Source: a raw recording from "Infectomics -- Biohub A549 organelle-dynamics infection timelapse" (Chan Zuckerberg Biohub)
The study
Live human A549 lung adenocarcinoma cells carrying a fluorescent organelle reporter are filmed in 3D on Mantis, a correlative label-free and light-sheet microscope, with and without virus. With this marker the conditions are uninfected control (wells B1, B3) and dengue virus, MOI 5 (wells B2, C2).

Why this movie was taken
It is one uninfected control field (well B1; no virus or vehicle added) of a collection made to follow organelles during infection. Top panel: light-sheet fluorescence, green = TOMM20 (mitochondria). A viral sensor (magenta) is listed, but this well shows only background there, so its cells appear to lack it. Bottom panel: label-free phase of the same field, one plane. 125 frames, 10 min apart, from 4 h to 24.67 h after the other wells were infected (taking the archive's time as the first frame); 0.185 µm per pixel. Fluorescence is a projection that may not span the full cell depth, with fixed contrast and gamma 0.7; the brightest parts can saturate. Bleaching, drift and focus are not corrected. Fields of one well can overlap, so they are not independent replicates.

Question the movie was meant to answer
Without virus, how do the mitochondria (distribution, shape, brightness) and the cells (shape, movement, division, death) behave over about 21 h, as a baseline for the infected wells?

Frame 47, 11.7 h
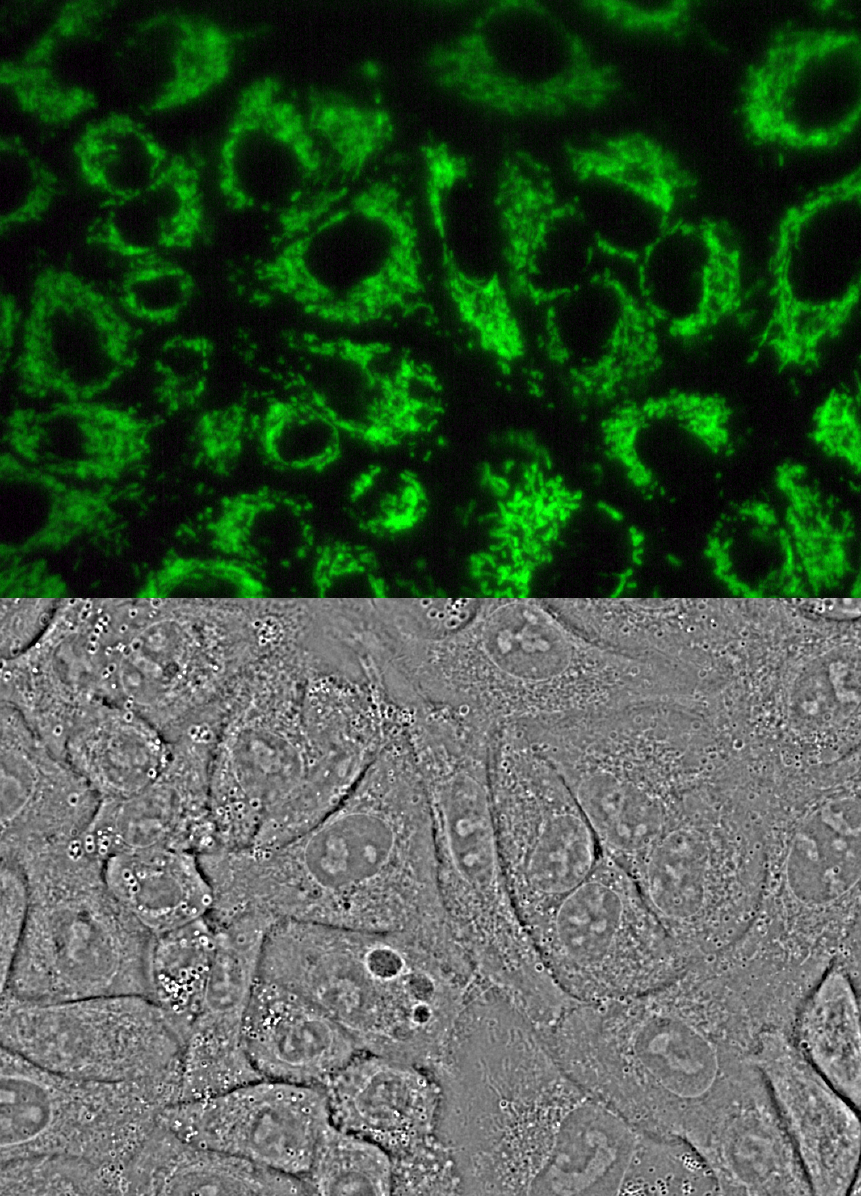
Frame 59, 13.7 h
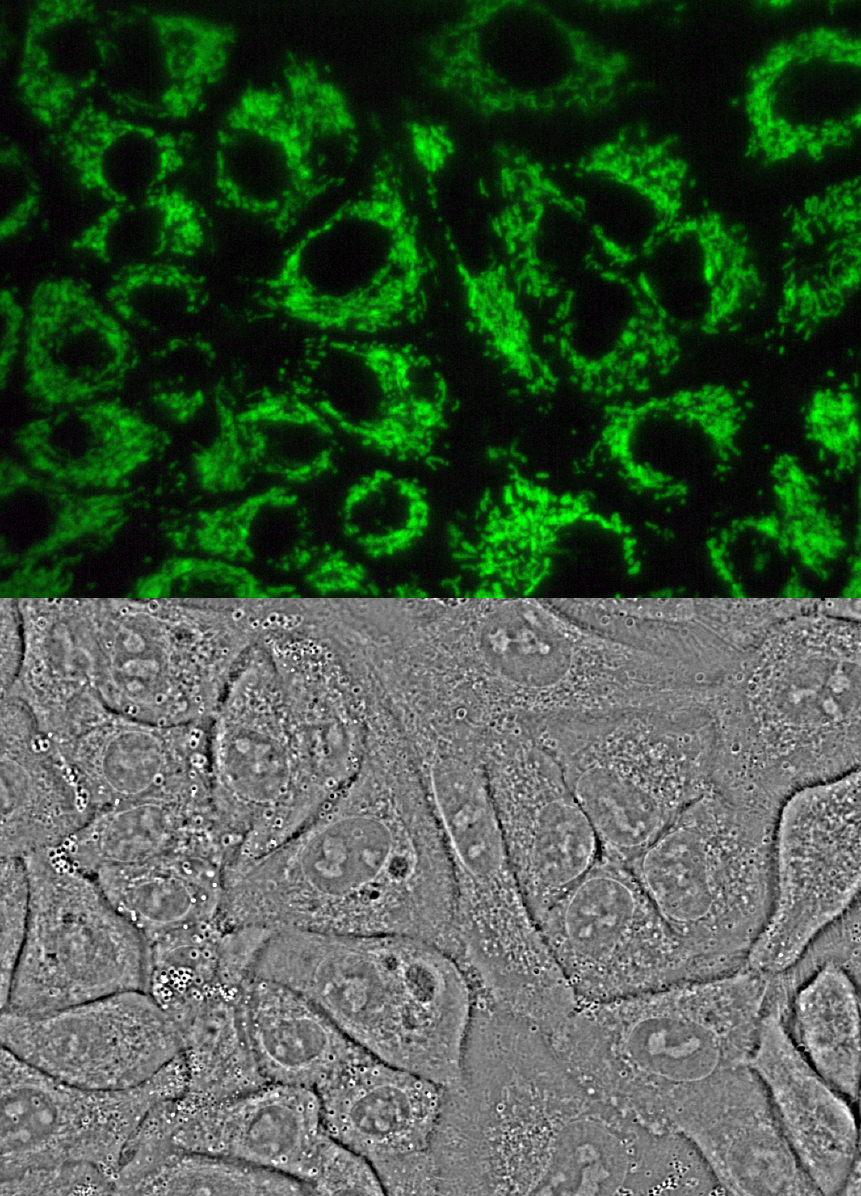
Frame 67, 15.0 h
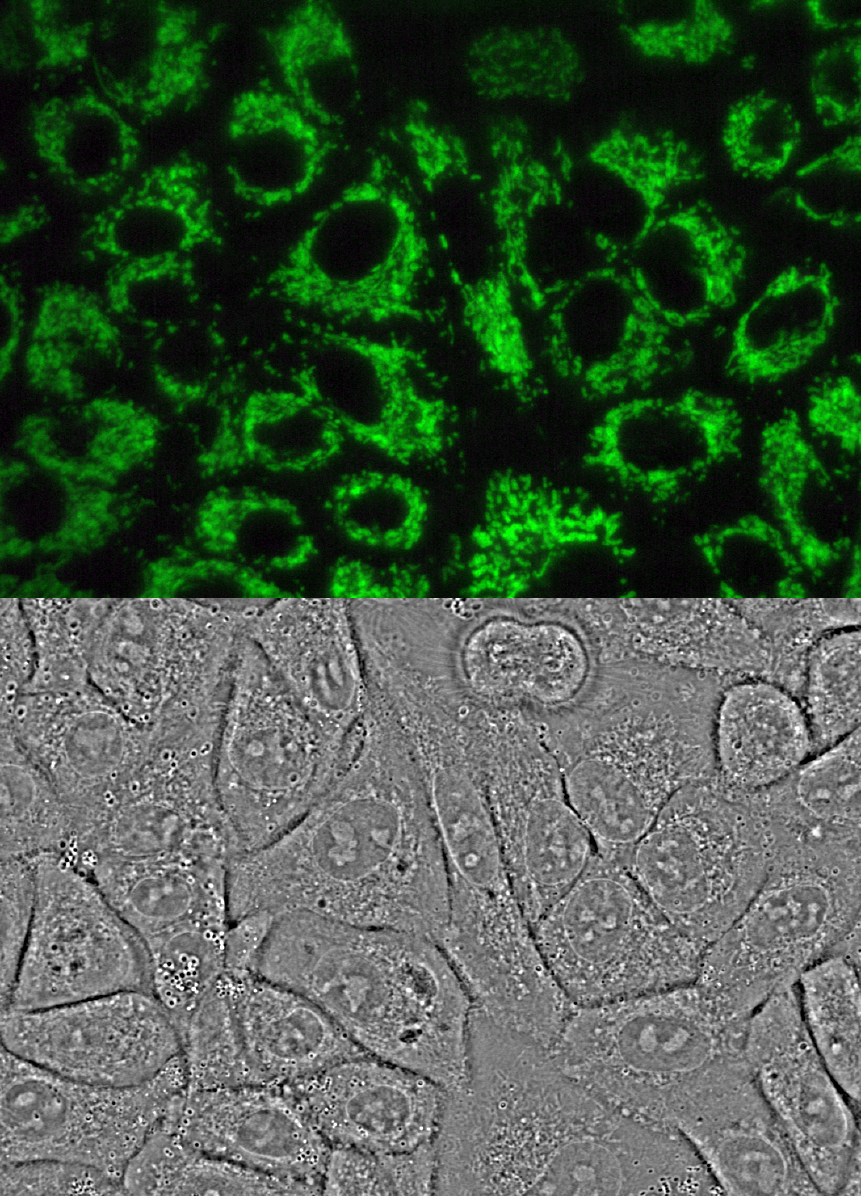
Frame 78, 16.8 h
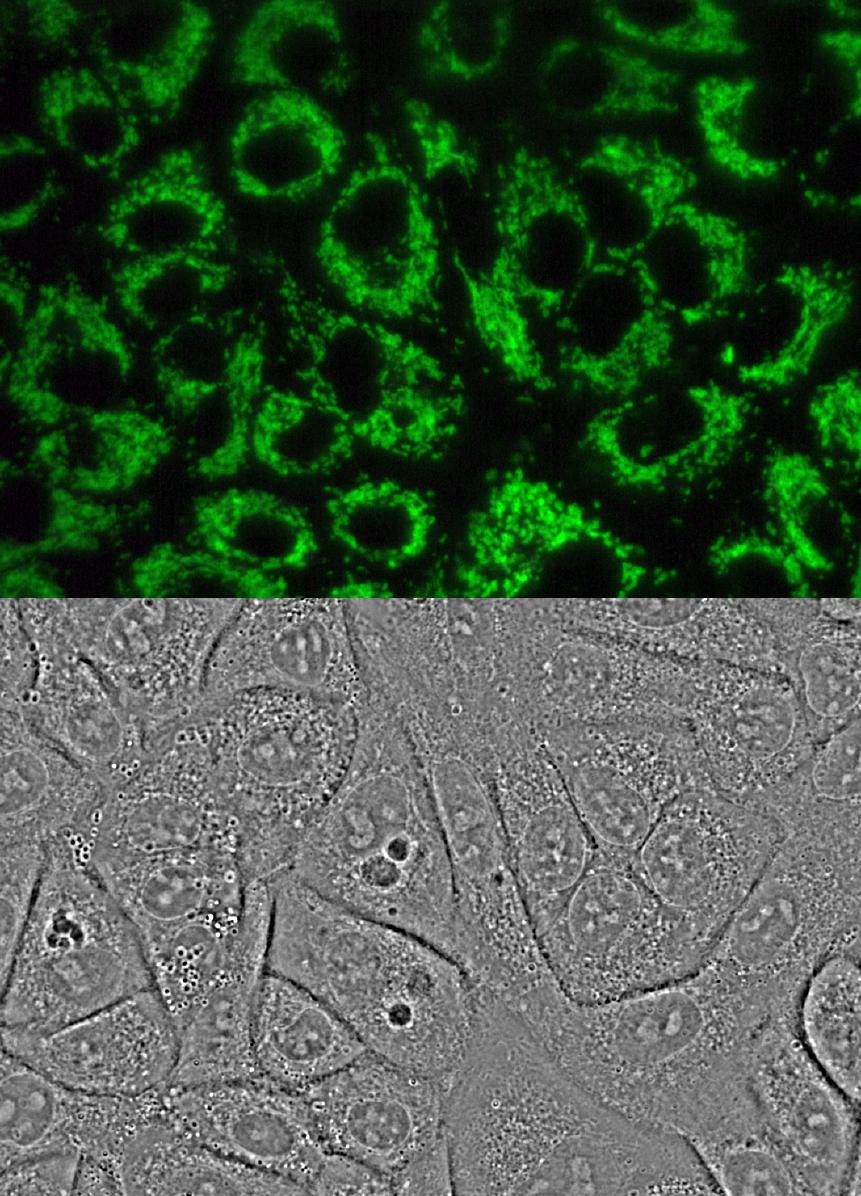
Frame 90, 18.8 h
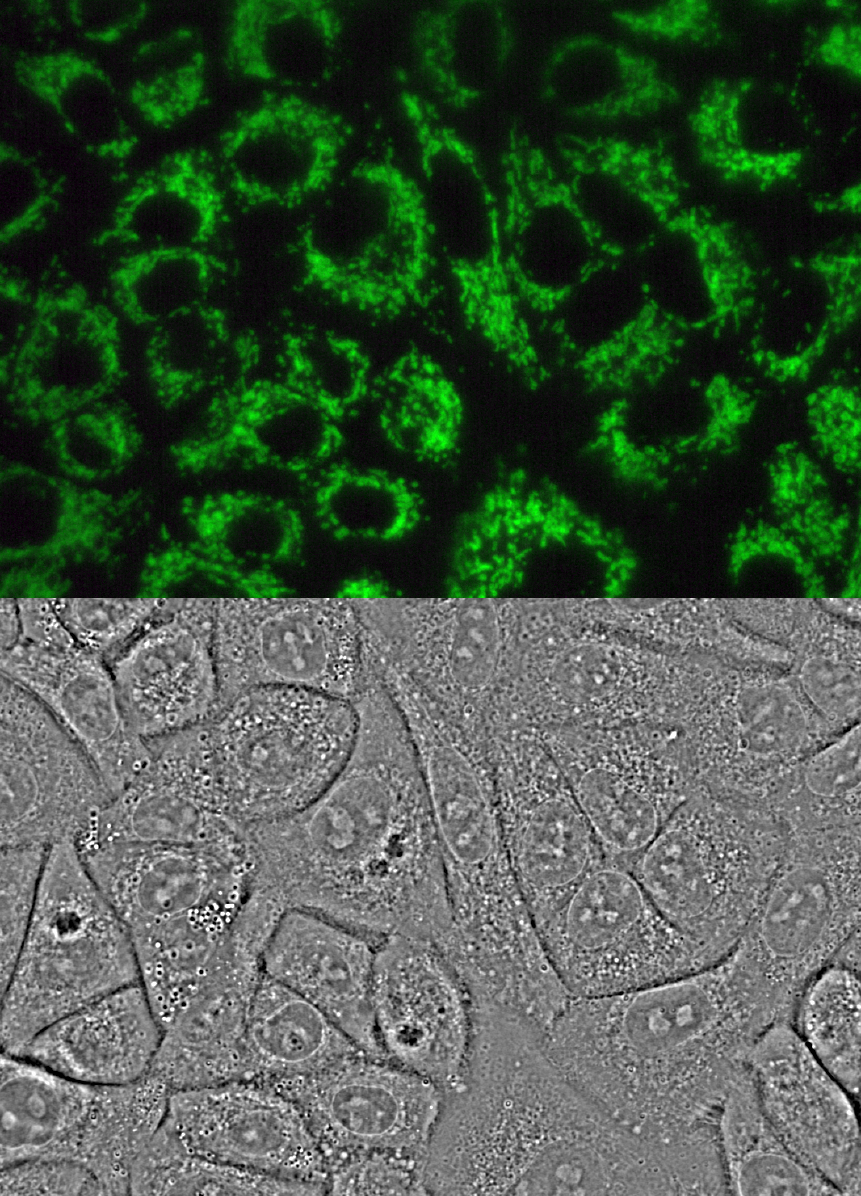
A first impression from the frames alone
Large vacuoles swell and collapse over hours in several virus-free cells. Seen: phase-dark bodies grow into sharply bounded spheres (12.2 h, 17.5 h, 24.2 h) and shrink or become clusters between. Matching holes open and refill in the mitochondrial network, so the change is not only focus. Nuclei stay intact and all three cells divide. Established: endolysosomal vacuolation and macropinosome swelling can be reversible in other cells. Inference: slow alternation of fluid entry or fusion with ion efflux or fission. The trigger and identity are unknown, and only a few cells do it.

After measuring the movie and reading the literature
One uninfected cell's vacuoles repeatedly fragment and re-form
In one uninfected lung cancer cell, watery-looking vacuoles up to about 7 micrometres wide repeatedly broke into clusters and formed again, while two neighbouring cells showed mainly a single rise and fall.

Three uninfected A549 cells in this field show large watery-looking vacuoles that rise and fall, but clear repetition is seen in one of the three, and in one of six movies. No label identifies the compartment, and no 3D volume or perturbation test could be run; mechanism is inference throughout.

In the 'upper' cell a phase-dark, bright-rimmed body grows beside the nucleus over frames 74-82 to about 7 µm across; dark area rises from 10.3 to 50.6 µm2. One frame later its edge is a rosette of small spheres. Area is almost unchanged to frame 85, then 15.7 µm2 by frame 91. A smooth body is back at frames 93-95 and segments at 96-98; another is single at 106-108; after division one daughter shows a cluster, then a sphere, which fragments at 123-125. 'Collapse' is thus mainly fragmentation followed by loss or dispersal.

For frames 74-91, focus is a poor explanation: the mitochondrial hole opens and closes with the phase body (inside/surround 1.0, 0.29, 0.86). Later this support weakens: the ratio stays at 0.56-0.74 over frames 94-103 and is 0.58 at frame 113 when little dark area remains. In the second event area did not drop when segmentation began. The overall correlation (-0.83) is inflated by missed masks and blur. Field sharpness is unrelated to area, but drifts and cannot detect a local shift in z. Single-plane phase and a partial projection can distort size, though they would hardly create the rosette.

The lower cell has one large episode (15 to 52 to 13 µm2, frames 44-57) and weaker ones. The triangular cell rises and falls once. Upper and triangular peaks nearly coincide, but the lower cell peaked about five hours earlier and most neighbours show nothing, so a shared trigger is unlikely. Upper and lower cells divide, against terminal vacuolation.

Elsewhere, one field of the same well has smaller changing vacuoles. In well B3 one cell kept about 20 vacuoles for 17 h without collapse, against cycling as a general rule. Other fields were only sampled.

The best inference is endolysosomal or macropinosome-derived vacuoles. The nearest opened paper reports reversible, drug-induced vacuoles in lines including A549, with under 3% of untreated cells vacuolated; others describe macropinosome shrinkage favouring budding and osmotic vacuoles. The record does not mention vacuoles. What remains as new is spontaneous repetition in one untreated lineage: a new case of a known kind, useful mainly as a caution that large vacuoles in infected wells need not be viral.

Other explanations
1. Constant vacuole moving through the focal plane: about 5% for f74-91, about 20% for the later smaller changes. For: single phase plane, and holes at f94-113 that do not refill in step. Against: rosette geometry and the hole closing by f91. Not formally excluded without 3D phase.
2. Separate vacuoles replacing one another: about 25-30% for later cycles and across mitosis; low for f74-89, where frame-to-frame continuity is good.
3. Shared osmotic, temperature or medium change: under 10%. Upper and triangular peaks fall close together (f82 and f83), which is for it; the lower cell peaked at f52 and most neighbours show nothing.
4. Light stress or reporter expression: cannot be judged, about 20% as a contributor. Clusters exist at frame 1; no unilluminated control.
5. Dying-cell vacuolation: under 5%. Upper and lower cells divide.
6. Lipid droplets: under 5%; bodies are phase-dark, deformable and several µm wide.
7. Virus: the well is uninfected according to the record.

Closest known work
Nearest, opened in passages: PMC10803372. p38 inhibitors that also hit PIKfyve give reversible endolysosomal vacuoles in lines including A549; vacuoles collapse after washout; under 3% of untreated (DMSO) cells were vacuolated at 24 h. Same: phase-visible large vacuoles, reversibility, rare occurrence in untreated cells. Differs: drug-driven; no spontaneous repeated cycles in the passages read. Left as new: repetition without drug, in one cell lineage, with unlabelled vacuoles.
PMC9203271 (opened, passages): macropinosome shrinkage by ion efflux facilitates budding, in macrophages and EGF-stimulated HT-1080. Differs: one-way resolution of newly formed macropinosomes.
PMC11599563 (opened, passages): hypotonicity or chloride loss gives slow, mostly LAMP-1-positive vacuoles, reversible in isotonic medium. Differs: imposed trigger.
PMC8610251 (abstract opening only): lysosomes undergo repeated fusion-fission cycles; PIKfyve inhibition coalesces them.
PMC9630563 (abstract opening only): large macropinosomes fragment into tubules and smaller vesicles.

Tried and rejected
First segmentation merged the vacuole with the cell edge at f112, 114, 115, 119 and 122 (upper) and f80 (lower); discarded. The tighter version misses clusters at f87, 104 and 105, and these points also inflate its hole-area correlation. A first field-wide detector crashed; the repaired one finds visible vacuoles in the main movie and B3_001000, but its late rise in the infected field coincides with rounded and dead cells and was not hand-checked, so no prevalence or infected-versus-control comparison is claimed. A link to coming mitosis: several vacuolated cells divide later, but division is common over 21 h, so nothing is claimed. Yeast vacuole fragmentation was searched; no such paper was opened, so no comparison is drawn. Could processing have produced it? The phase is one plane of a high-pass-looking reconstruction, which can grey the inside of large bodies and dim those leaving focus; the fluorescence is a projection that may be partial in depth, gamma 0.7, so ratios are display values. These can distort areas and ratios but would not readily make a smooth sphere turn into a rosette of separately rimmed spheres with continuity from frame to frame. No temporal averaging is stated and every frame was kept.

